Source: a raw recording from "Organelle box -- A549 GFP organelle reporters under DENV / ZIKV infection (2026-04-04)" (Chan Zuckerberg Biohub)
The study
Live A549 human lung adenocarcinoma cells, each well carrying one GFP-tagged organelle marker, were imaged in 3D every 6 h on a spinning-disk confocal under three conditions: uninfected, Dengue virus-infected and Zika virus-infected. For this marker there is one well per condition, with 9 fields each; fields of one well may overlap and are not independent replicates.

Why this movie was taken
It is one field of the uninfected control (well C4), for comparison with Dengue (C5) and Zika (C6) fields shown at the same scale, frame spacing and fixed contrast. It was not selected for any event. Left: GFP-tagged RPL36, a ribosome marker, as the archive's maximum projection, which may not span the full cell depth; gamma 0.7, reduced in size, brightest parts can saturate. Right: label-free phase of the same field, one plane, reconstructed from brightfield. Machine-predicted nucleus and membrane channels are not shown. Scale 0.352 µm per pixel. Five frames at 0, 6, 12, 18 and 24 h after the first frame; filming began a few hours after virus was added to the infected wells. Cells can move, divide or detach unseen between frames. No correction for bleaching, drift or focus was added.

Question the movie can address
Without virus, do the distribution and brightness of the RPL36 signal, and the cells' number, shape and position, change or stay the same over 24 h?

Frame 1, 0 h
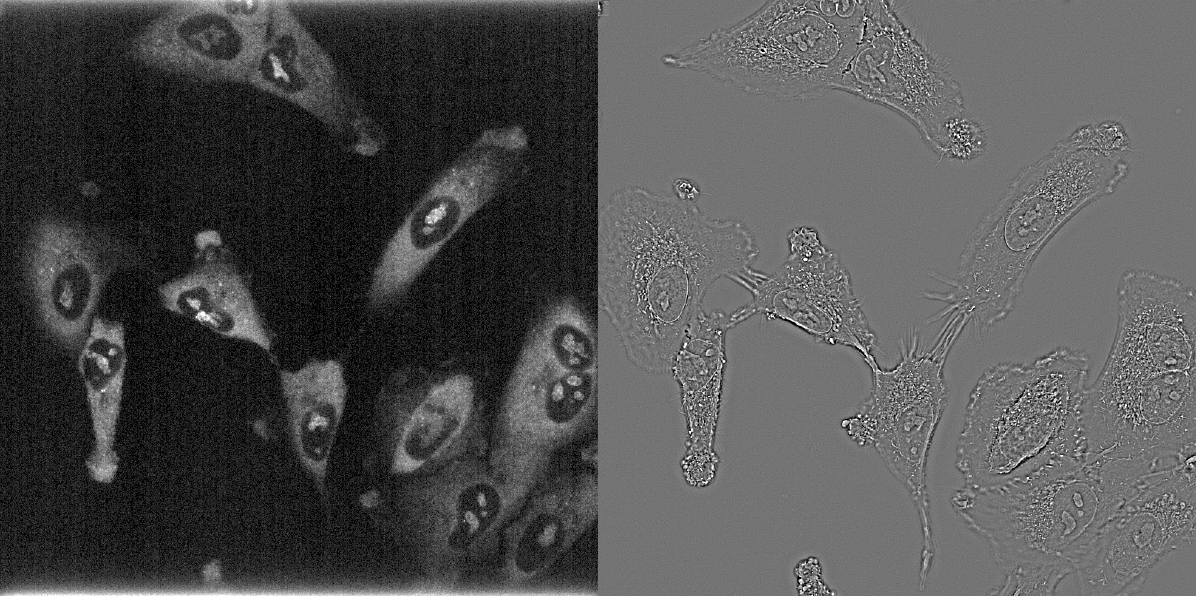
These A549 cells are displaying their ribosome production line. RPL36 is a protein of the large (60S) ribosomal subunit: it is made in the cytoplasm, imported into the nucleus, built into pre-60S particles in the nucleolus, and exported to join translating ribosomes. The tag therefore reports both the assembly site and the finished pool, though not translation rate, and some of it may be unassembled protein. Dengue and Zika depend on host ribosomes to translate their RNA genomes; this uninfected well shows how much the pool and the cells change without virus.

At the start, most cells look like they are in active interphase, with RPL36 concentrated in one to several nucleoli, sparse in the surrounding nucleoplasm and spread through the cytoplasm. Marker level and nucleolar shape already vary between cells. About a dozen cells are sparsely spread, with open space to migrate or divide into; several are elongated, with thin tails and fine fibres that suggest attachment and movement. One compact cell near the lower-right group has a blurred nucleolus and less contrast between nucleus and cytoplasm. It may be approaching mitosis, but cytoplasm above the nucleus in this projection could look similar.

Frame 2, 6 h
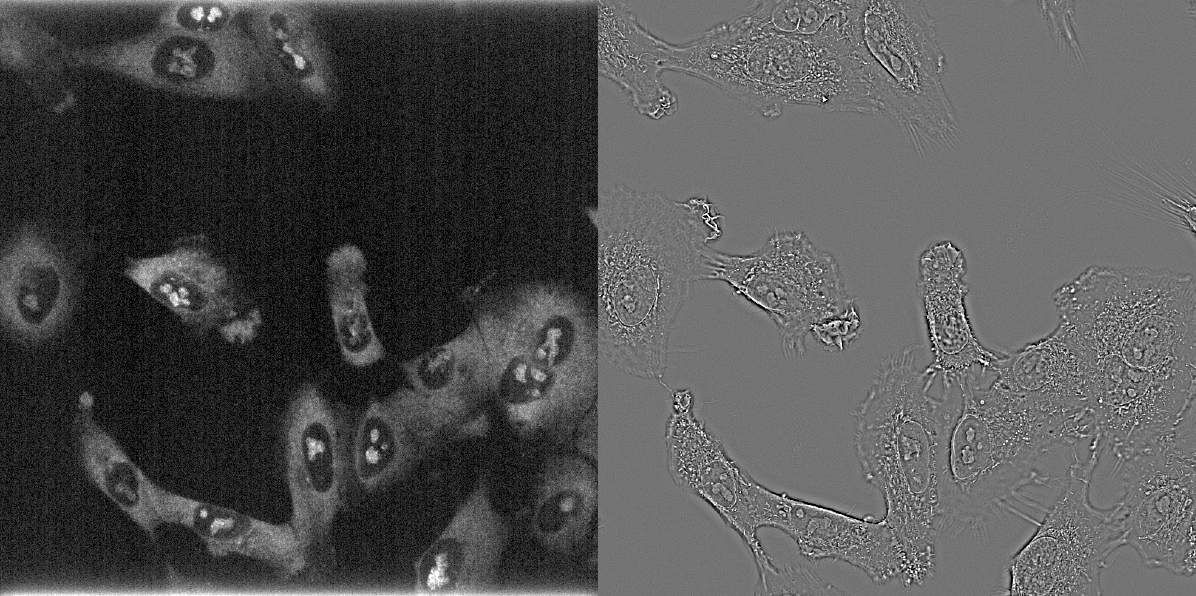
Over these 6 h the cells have mostly migrated, while their ribosome production line has kept the same layout: RPL36 still fills discrete nucleoli, stays low in the nucleoplasm and spreads through the cytoplasm. The elongated cell in the open space has gone; a cell at the nearby field edge now trails long fibres back toward that space, so it may have crawled out. Other cells have joined into a band along the lower part of the field, where two are stretched end to end with a smooth inward-curving edge, as expected of cells pulling on one another. RPL36 fades toward the flat margins of spread cells, probably because the cytoplasm is thin there rather than ribosome-poor; around the nuclei, the broadest cell is among the brightest.

The compact cell suspected of nearing mitosis can no longer be identified. Two cells nearby have small nuclei with faint, ragged nucleoli, which would suit daughters rebuilding nucleoli after division, but no division was seen and they could be arrivals. The close pair of nuclei at right has stayed together within one broad cytoplasm, suggesting a binucleate cell.

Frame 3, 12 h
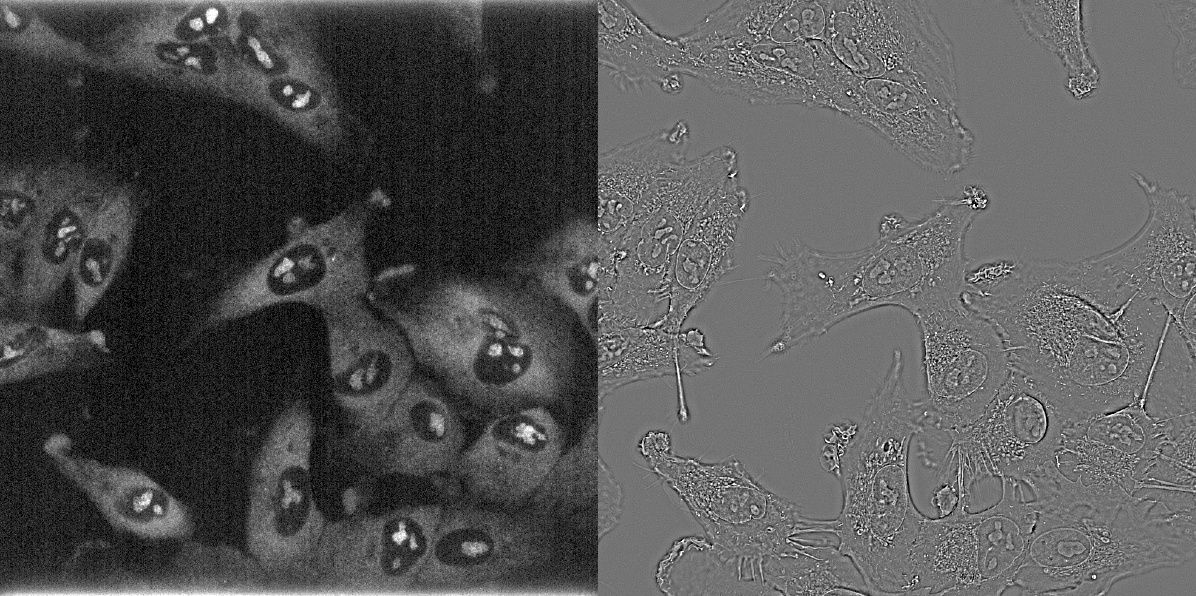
The uninfected cells are still moving and filling the field, and their ribosome assembly layout is unchanged. Visible nuclei rise from about 15 to 19 or 20: several appear near the left edge and another joins the upper group. Crawling in, division or both could explain this, since mitosis in cultured cells typically takes about an hour and would easily fall between frames. No rounded or dividing cell is caught. In the centre, cells have spread into a connected chain, with pointed protrusions and ruffled tips that contain RPL36, as expected where cytoplasm extends into them.

The two small nuclei with faint, ragged nucleoli are no longer seen in that form. Nuclei in the same area now hold better-defined nucleoli, which would suit rebuilding after division, but turnover of cells makes their identity uncertain. The presumed binucleate cell may persist as the broad cell with two closely overlapping nuclei. RPL36 shows no general loss from nucleoli or cytoplasm, so assembly sites and pool look stable without virus.

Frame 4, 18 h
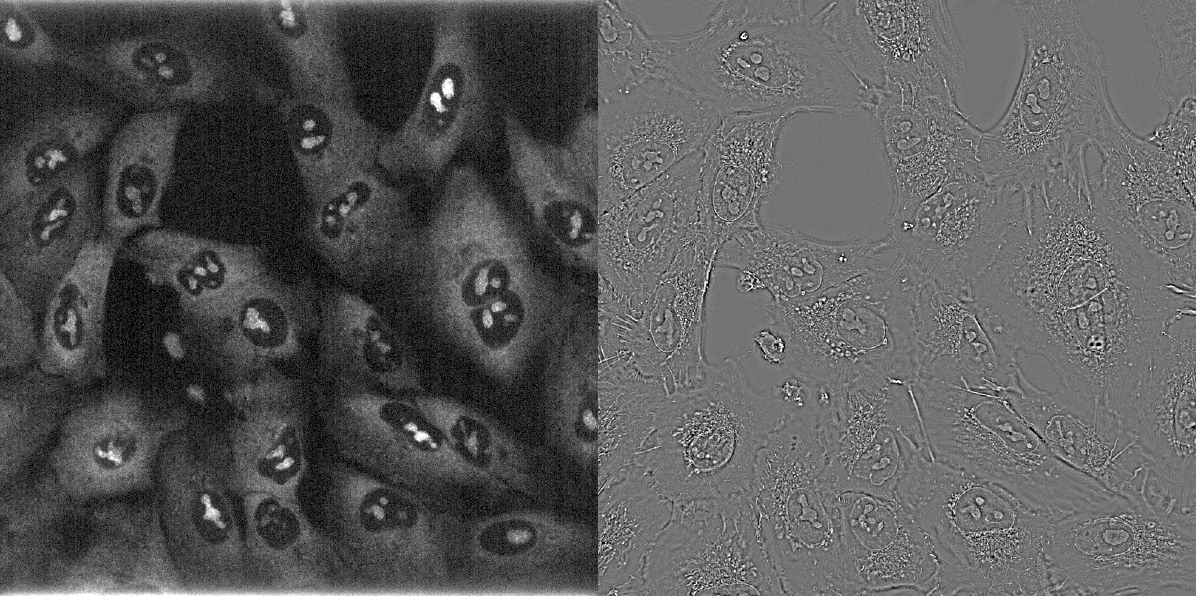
The uninfected cells have nearly closed the sheet: visible nuclei rise from about 20 to 25, and open ground falls from about 30% of the field to 7%, left as a few gaps. The compact upper group is no longer there as such, and spread cells bridge toward the centre and left, probably through migration plus unseen division. Smooth, inward-curving edges around the remaining gaps suggest cortical tension between anchored neighbours. RPL36-containing bodies up to about 10 µm long in and beside one gap may be shed cytoplasm or cell remnants.

The likely binucleate cell persists, its two nuclei pressed together within one elongated cytoplasm. In phase a continuous boundary crosses between them, and they were distinct ovals at 0 and 6 h, so a single lobed nucleus is unlikely. Each has its own nucleoli, so both appear to support ribosome assembly. One lower-left cell has dense granules around the nucleus and cytoplasm over part of it, perhaps because it is thickening; its bright nucleolus and smooth nuclear rim show that it has not entered open mitosis. A few other nuclei are notched or lobed but also hold nucleoli. Nucleolar brightness still varies from cell to cell, while RPL36's overall layout holds despite crowding.

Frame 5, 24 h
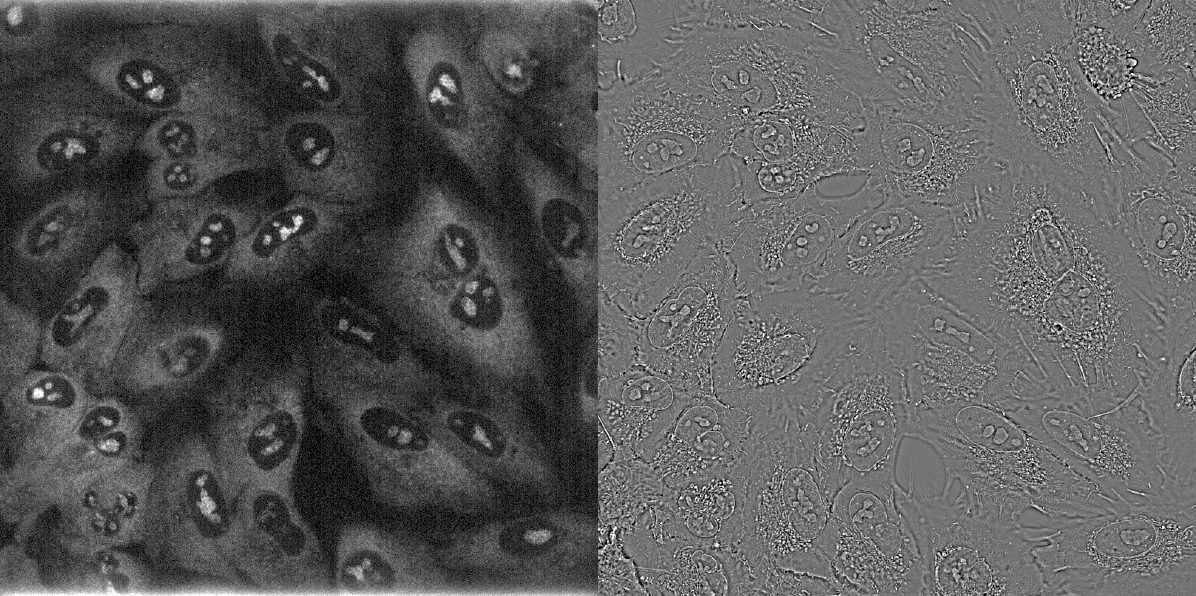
The uninfected cells have now almost completed the sheet. Nuclei rise to about 30, and thin cytoplasm covers the former left-hand gaps, where RPL36 is faint but phase shows cell texture. The small bodies there are gone, perhaps cleared or engulfed. One small smooth-edged opening near the top is probably what remains of the central gap; another, about 20 µm across at lower centre, lies where cells met at 18 h, suggesting that neighbours still pull apart locally.

The likely binucleate cell's nuclei still abut along a shared border in phase, but less RPL36-free nuclear area overlaps and each outline is clearer. Two small nuclei lie close together in the upper left, perhaps recent daughters or another binucleate cell. Near the lower left, one cell's RPL36 spots are nucleoli inside a cluster of at least three rounded nuclear lobes or small nuclei, each with a smooth rim in phase. Intact rims argue against mitosis; in other cells, multinucleation has been linked to faulty exit from mitosis [PMC8035210], which is a guess here. Two neighbours also have paired or lobed nuclei. A granular, blebbed cell at upper right has contracted on retraction fibres but keeps a nucleolus, so it could be rounding up early or dying.

Across 24 h, number, position and shape change greatly, while RPL36's nucleolar–cytoplasmic layout persists without obvious overall loss. Infected fields must be judged against this crowding, cell-to-cell variation and irregular nuclei.

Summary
These uninfected A549 cells make RPL36 in the cytoplasm, import it into the nucleus, build it into pre-60S particles in nucleoli and export them to the cytoplasmic ribosome pool. That cycle explains the pattern in most cells in all five frames: strong nucleoli, sparse nucleoplasm and a filled cytoplasm.

Around this steady layout the population changed greatly. At 0 h about 13 nuclei were scattered among elongated or spread cells, and about half the field was open. By 6 h (about 15 nuclei) several cells had moved or left the field, and by 12 h (about 20) a connected central chain had formed. At 18 h (about 25) the cells made a nearly closed network with several smooth-edged gaps, about 7% of the field. At 24 h (about 30) they covered nearly everything except small openings.

Untreated A549 cells doubled in about 24 h in one study [PMC7781920], so division could supply much of this rise, with net arrivals probably adding to it. No clear mitotic figure was caught here. Other uninfected fields of this well do catch rounded cells with RPL36 spread evenly and no nucleolus, one with a dark band like a chromosome plate, so division is plausible, but the split is unknown.

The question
The movie answers this largely, for one field. RPL36's distribution stays the same in kind: the nucleolar–cytoplasmic layout recurs from 0 to 24 h, even in cells with lobed or multiple nuclei, and nucleoli stay about 2.7 to 3 times brighter than nearby cytoplasm. Brightness shows no steady loss: typical nucleolar and cytoplasmic levels are about 20% lower at 24 h than at 0 h after a high at 12 h, but three other fields of the well show no such fall. Cell thickness, bleaching, focus and cell turnover prevent a claim that the amount per cell is constant. Number, position and shape clearly change: compare 0 h with 24 h, when nuclei have more than doubled and isolated cells have become a crowded sheet. Six-hour gaps hide most divisions and identities. This is one field of one well, so it cannot establish how Dengue or Zika fields differ.

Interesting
1. A probable binucleate cell persists through the movie. Its two nuclei stay side by side, pressed together at 12–18 h and still abutting in phase at 24 h, each keeping nucleoli. This could reflect failed cytokinesis or fusion, although overlapping cells remain possible. Confidence is moderate to good; membrane and DNA labels in 3D, with imaging every few minutes, would test its origin.

2. One lower-left cell at 24 h has RPL36 in several nucleoli spread over at least three smooth-rimmed nuclear lobes or small nuclei. The rims argue against mitosis; an earlier faulty division is one guess, and dying is less likely because the rims and nucleoli persist. Paired or lobed nuclei also appear in its neighbours and in other uninfected fields, so they are no sign of virus by themselves. Confidence is good in the shape and low in its cause. Live DNA and lamin labels followed through division would show how it forms.

3. Granular knobs containing RPL36 cap several cell ends at 0–12 h, and similar bodies lie beside cells at 12 h and in a gap at 18 h, but not there at 24 h. Cells may shed ribosome-bearing cytoplasm from retracting ends and later clear it. Migrasomes left by migrating cells are typically 0.5–3 µm [PMC11473597]; these bodies, about 10 µm or more long, are too large to be single ones. Confidence is low, because detachment was not seen. Minute-scale membrane imaging, with ribosomal RNA staining of the bodies, would test shedding and uptake.

